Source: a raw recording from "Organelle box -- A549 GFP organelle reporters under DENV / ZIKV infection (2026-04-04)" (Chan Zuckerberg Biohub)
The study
Live A549 human lung adenocarcinoma cells, each well carrying one GFP-tagged organelle marker, were imaged in 3D every 6 h on a spinning-disk confocal in uninfected, Dengue-infected and Zika-infected wells. The collection allows organelles to be compared across these conditions; with this marker there is one well per condition and nine fields per well.

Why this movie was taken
It is one uninfected control field (well C4), not chosen for what it shows. Left: GFP-tagged RPL36, a marker for ribosomes, as the archive's maximum projection, which may not span the cells' whole depth. Right: label-free phase of the same field, one plane. Scale 0.352 µm per pixel. There are only five frames, at 0, 6, 12, 18 and 24 h after the first, so cells can move, divide or detach unseen between them. Filming began a few hours after virus was added to the infected wells; no virus dose is given. Fluorescence is reduced in size and shown with gamma 0.7 and fixed contrast; the brightest parts can saturate. Bleaching, drift and focus are not corrected. Fields of one well may overlap and are not independent replicates.

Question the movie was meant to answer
Without virus, how is RPL36-GFP distributed in the cells, and what, if anything, changes in the signal or in the cells' number, shape and position over 24 h?

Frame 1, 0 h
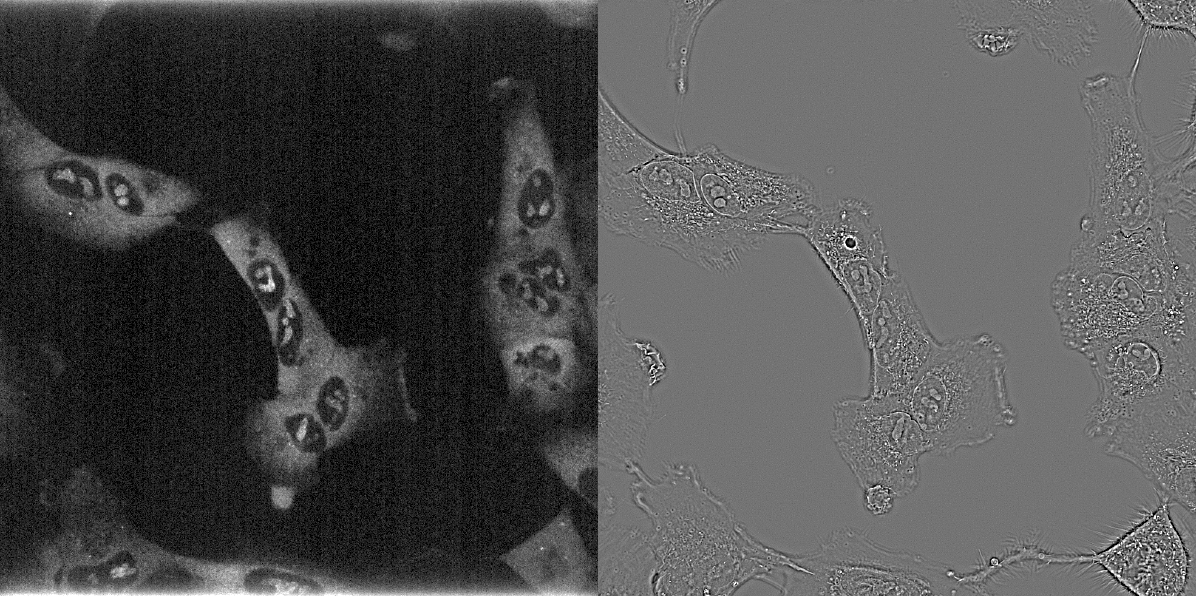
Most of these A549 lung cancer cells are in interphase and making ribosomes, and RPL36-GFP shows both ends of that production line. RPL36 is a protein of the large (60S) subunit. From other work, it is made in the cytoplasm, imported into the nucleus and built onto ribosomal RNA in the nucleolus; the pre-60S particles then leave through nuclear pores and mature for translation. The marker fits this route: it fills the cytoplasm, concentrates in several irregular nucleoli per nucleus, and is sparse in the nucleoplasm, where particles probably only pass through. GFP alone cannot separate assembled ribosomes from free RPL36.

One cell, cut by the lower edge of the field, is dividing. It is thick and drawn up on many retraction fibres, and in phase a band of short stacked rods, probably chromosomes near metaphase, crosses its middle. RPL36-GFP dips by only about a quarter along that band and shows no nucleolus or nuclear outline: nucleoli come apart in mitosis and most of their proteins spread into the cytoplasm (PMC7397901), while condensed chromosomes leave the ribosomes little room.

Small cytoplasmic holes in the signal probably mark vacuoles or other compartments that exclude ribosomes; one, in the upper cell of the central chain, lies near a round vacuole-like body in phase. In the right-hand group, a lobed nucleus is crowded against a neighbouring nucleus. The chain's lowest cells spread a broad lamella with a thickened, probably ruffling edge; its faint signal fits a thin cytoplasm. A small rounded, RPL36-rich body at the chain's tip could be a bleb or cell fragment.

The cells are sparse, about fourteen nuclei plus the dividing cell, with open substrate to spread into. Without virus, the next 24 h test how stable this pattern is as cells move and divide.

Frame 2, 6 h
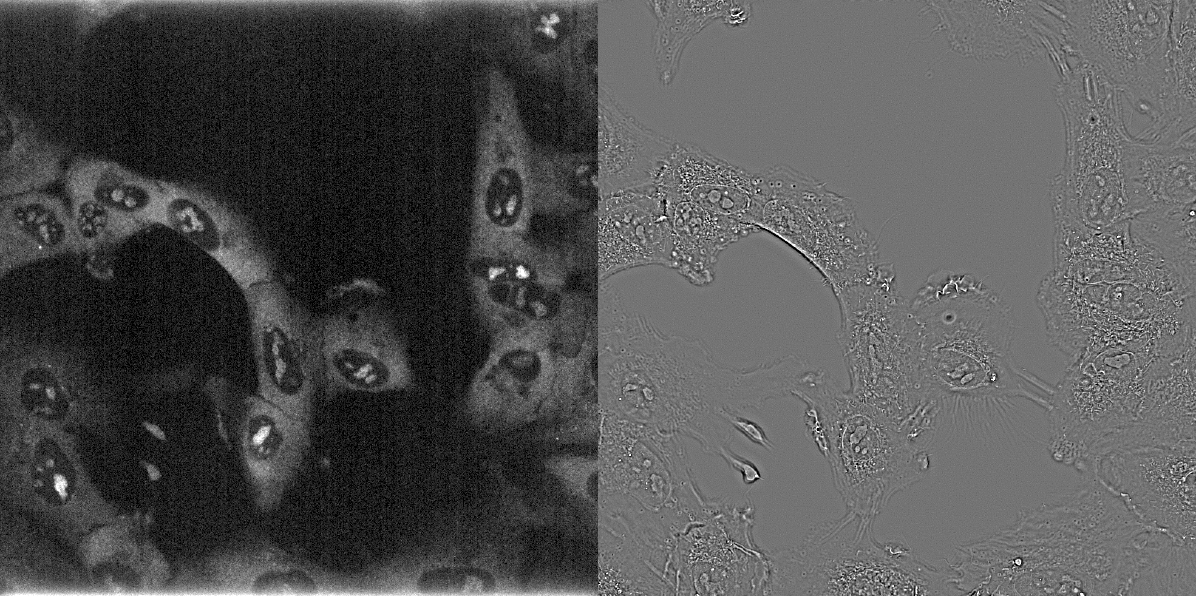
The uninfected cells are mainly migrating and remodelling their contacts, while ribosome production keeps its layout: RPL36-GFP still fills the cytoplasm and concentrates in nucleoli. The chain now joins the left-hand group in an arc with a smooth, concave free edge, probably held under actomyosin tension between adhesions. Beside it, one cell has a ruffle facing the open gap and fine retraction fibres trailing opposite, so it is polarised and probably moving toward the ruffle. It is probably the earlier lamellar cell turned: its nucleus lies about 16 µm from that cell's old position and the chain's lower cells keep their order. The round body it carries does not identify it, because another cell in the right-hand group has one too.

The cell in mitosis at 0 h is gone as a thick body and flat cells lie in its place, so it has probably finished dividing, though its daughters cannot be picked out. Nuclei rise from about fourteen to about twenty-two. More cells occupy the lower left, probably mostly by immigration or spreading. In the left-hand group two nuclei carry many small RPL36-rich spots, beside a nucleus that keeps its two round nucleoli, and the group has gained a nucleus. Nucleoli often look like this early after mitosis, before they gather into fewer, larger ones, so a recent division is likely, though none was seen. Brighter nucleoli in some cells may reflect focus rather than increased synthesis. The crowded region in the right-hand group now resolves into two adjacent nuclei, one smooth and one lobed.

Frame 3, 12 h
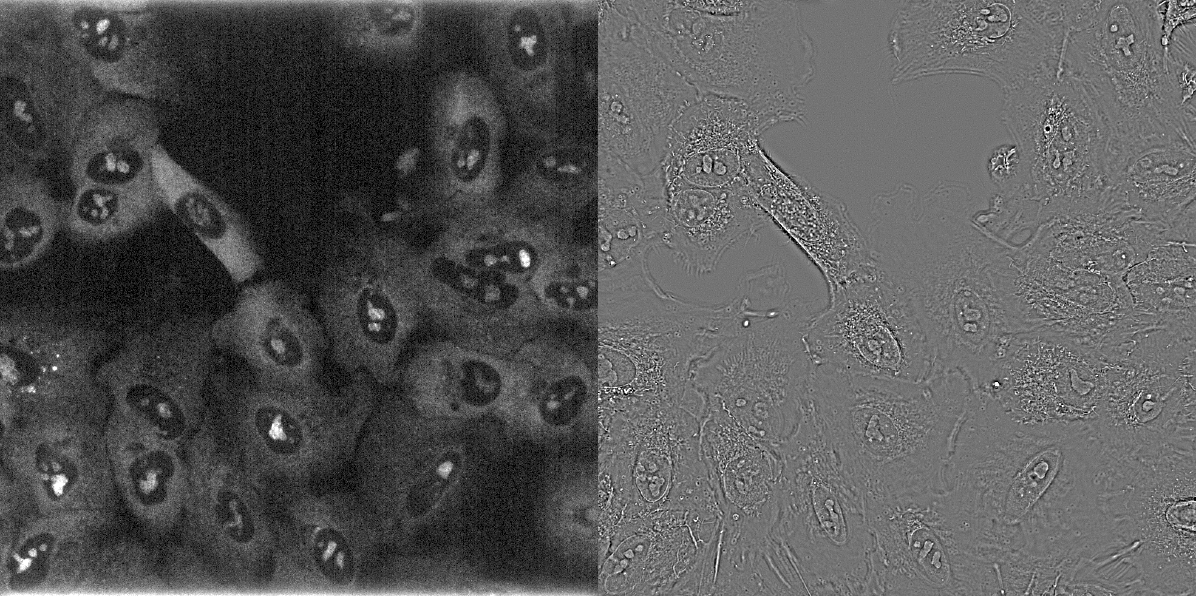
The cells are closing the lower gap by migrating, spreading and probably dividing, and ribosome production keeps its layout. Nuclei rise from about twenty-two to about twenty-seven. At the roughly 24 h doubling time reported for A549 (PMC7781920), six hours of division alone would add about a fifth, so division could supply most of this rise; cells also enter and leave at the edges, and no mitosis is clearly caught here, so the shares stay open. The newly covered area holds flat cells with broad, dim cytoplasm. Thinning explains this better than ribosome loss, since their nucleoli stay RPL36-rich, although bleaching or focus could contribute.

One cell of the former arc now bridges two groups as a taut, straight-edged strap. Its bright cytoplasm probably means it is thicker, pulled between its attachments, or expresses more reporter. The many-spotted nuclei are no longer evident in the upper-left group, where paired nuclei now hold a few larger nucleoli. If these are the same cells, gathering of nucleoli after division becomes more plausible. A left-edge cell has bright cytoplasmic puncta, perhaps lysosomes or aggregates. The lobed nucleus in the right-hand group is now long and constricted, still beside its smoother neighbour; the group's nuclei have moved roughly 15–20 µm toward the gap.

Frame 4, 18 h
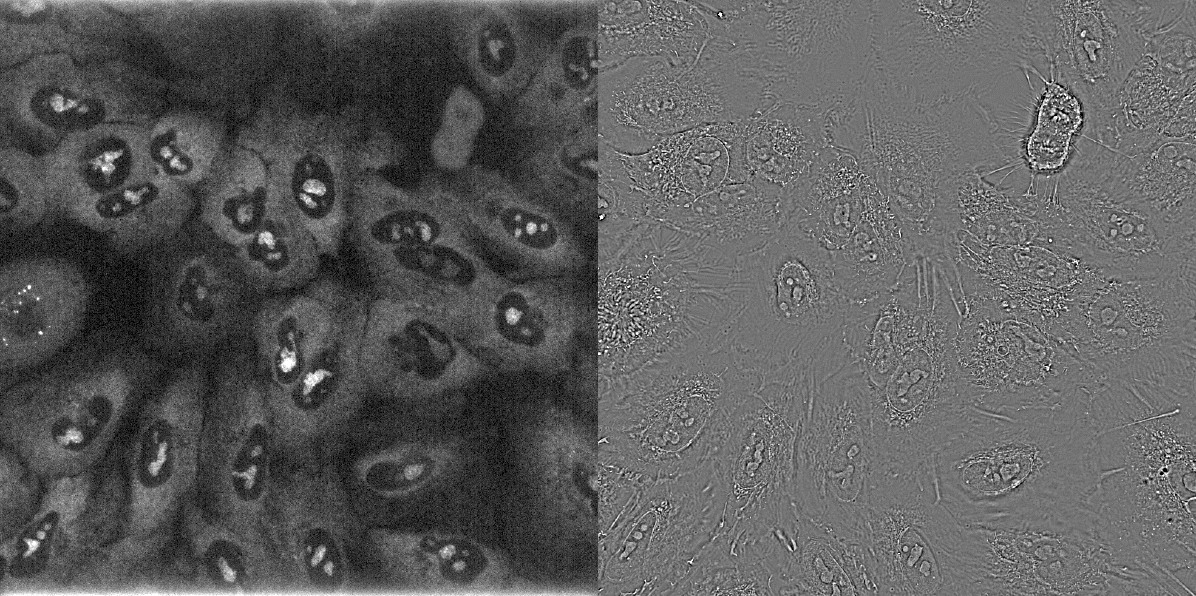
The uninfected population is proliferating: a cell in the upper gap is caught in anaphase or telophase, farther through mitosis than the near-metaphase cell at 0 h. It has rounded up and pinched at the waist, with retraction fibres still tethering it to the substrate, which fits a cell entering or in cytokinesis. In phase each half holds a compact mass, probably the separated chromosome sets, about 12 µm apart. RPL36-GFP is nearly even throughout, dipping only slightly, by about 10–30%, at the two masses, with no nucleoli or nuclear outline. This is expected when the nuclear envelope has broken down, nucleoli have disassembled and most nucleolar proteins have spread through the cell (PMC7397901), leaving only the chromatin to exclude ribosomes. Its mother may be the cell that occupied this spot at 12 h.

The cells have also largely closed the upper gap, and nuclei rise from about twenty-seven to about thirty, besides the dividing cell. Division clearly contributes, though immigration probably still matters. Close nuclear pairs could be daughters or binucleate cells. The taut strap is no longer identifiable; it probably lost tension and spread as neighbours arrived.

Interphase cells keep RPL36-rich nucleoli, so crowding has not visibly disturbed ribosome production. A left-edge cell still carries bright puncta, suggesting persistent structures if it is the same cell.

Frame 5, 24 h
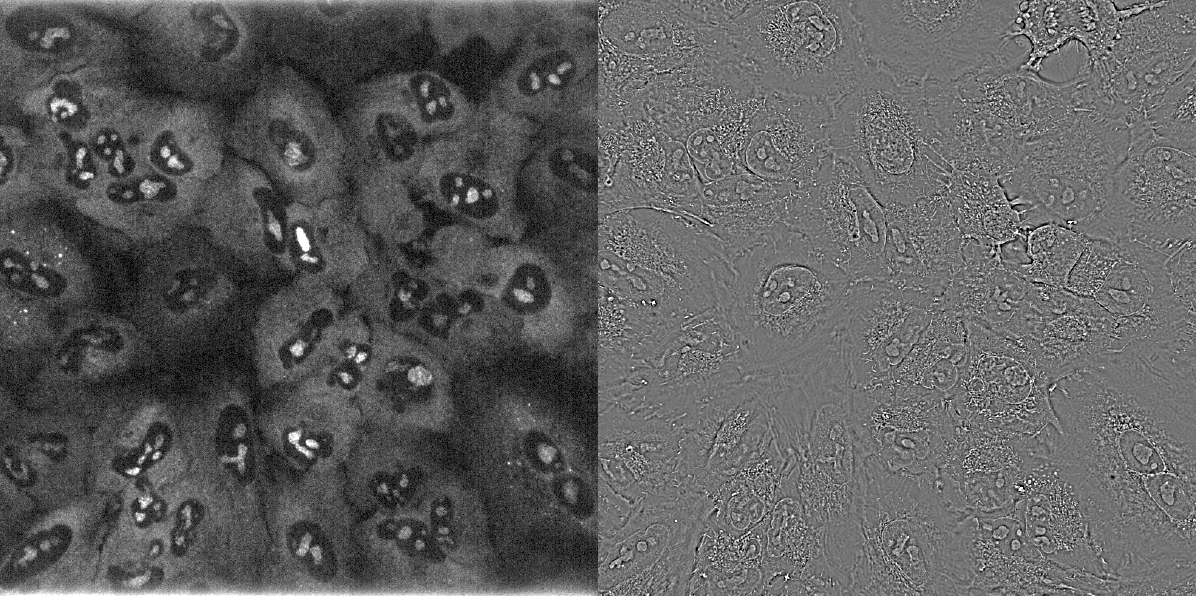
The uninfected cells keep dividing and filling the field, and the pattern of ribosome production survives division. A new mitosis is caught at the upper edge: a thick, blebbing cell holds two parallel bars in phase, about 13 µm apart, as expected of separated chromosomes in late anaphase. RPL36-GFP is nearly even in it, dims only faintly at the bars and shows no nucleoli. The cell caught in mitosis at 18 h is gone as a rounded body. Two neighbouring interphase nuclei with several small nucleoli lie about 14 and 21 µm from its old centre and may be its daughters, with nucleoli rebuilt as rRNA synthesis resumed, though the six-hour gap leaves this unproven. Nuclei rise from about thirty to just over forty, probably by division and immigration together.

In the central-right group, two rounded, thick cytoplasmic domains hold even RPL36-GFP with no clear nucleolus, and ragged edges run between them in phase. One contains a small dim disc, which may be a nucleus re-forming, so they could be daughters of a still more recent division; nucleus-free lobes of crowded cells remain possible.

The lobed nucleus of the right-hand group probably persists as one of two multilobed nuclei beside these domains, so its shape is not a passing mitotic stage. The cell next to it, with a bean-shaped nucleus and a vacuole-like body, now has one large RPL36-rich nucleolus. Nucleolar brightness still varies between cells, including one saturated rod, and focus may contribute. Between 18 and 24 h, cell number and packing changed far more than RPL36's distribution in interphase cells.

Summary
In these uninfected A549 cells, RPL36-GFP marks both ends of ribosome supply: nucleoli, where 60S subunits are assembled, and cytoplasm, where ribosomes translate. The nucleoplasm between them stays dim, as expected if pre-60S particles pass through without accumulating. At 0 h, about fourteen nuclei lie in sparse groups with open substrate, and one cell at the edge is near metaphase. By 6 h the cells have remodelled into an arc with a smooth, probably tensed edge, and one polarised cell shows a ruffle opposite its retraction fibres. By 12 h flat cells cover the lower gap, while one dense, taut cell bridges two groups. At 18 h a cell is caught in anaphase or telophase. By 24 h just over forty nuclei crowd the field, another cell is in late anaphase, and two interphase nuclei with nucleoli near the 18 h mitosis may be its daughters. In all three dividing cells RPL36 spreads almost evenly, dips only where chromosomes lie and shows no nucleoli, consistent with mitotic disassembly. Nuclei increase nearly threefold. At the reported doubling time of about 24 h (PMC7781920), division alone would give about twofold, so immigration probably helped, in proportions these intervals cannot resolve.

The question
The movie answers this partly. Distribution is clear in all five frames: RPL36-GFP fills interphase cytoplasm, concentrates in nucleoli and is sparse in nucleoplasm. The clear departures are the mitotic cells at 0, 18 and 24 h. Cell number and packing rise throughout, and many cells become flatter from 12 h. Typical signal around the nucleus falls by less than a fifth by 12 h and then largely recovers, while some nucleoli look brighter from 18 h; thinning, focus, bleaching and expression differences prevent reading this as altered ribosome production. Six-hour gaps hide most tracks and divisions. One field cannot represent the well, and without an infected field shown here, it provides a baseline rather than a virus comparison.

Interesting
1. Small RPL36-rich bodies without visible nuclei appear at the chain's tip (0 h), as two tapered bodies in the gap (6 h) and beside the shrinking upper gap (12 h). The 6 h pair taper into stalks that point back to a flat cell's thin margin, so they could be retracting protrusion tips; fragments torn from migrating cells, folded ruffles or small debris are also possible. Minute-scale imaging with DNA and membrane dyes would show their origin and whether they move.

2. A lobed nucleus in the right-hand group lies beside a smoother nucleus from 0 to 18 h, and two multilobed nuclei lie near there at 24 h. It could reflect failed division, an abnormal nucleus or squeezing by neighbours. I am fairly confident that it persists through 18 h, less so that a 24 h nucleus is the same. Lamin and DNA staining with continuous tracking would test this.

3. Bright cytoplasmic puncta occupy a left-edge cell at 12–24 h, the dividing cell at 0 h, and, more faintly, a lower-right cell at 24 h. They could be lysosomes taking up ribosomes, reporter aggregates or autofluorescence; I am unsure which. LysoTracker, an untagged control and a second ribosomal protein would separate these.

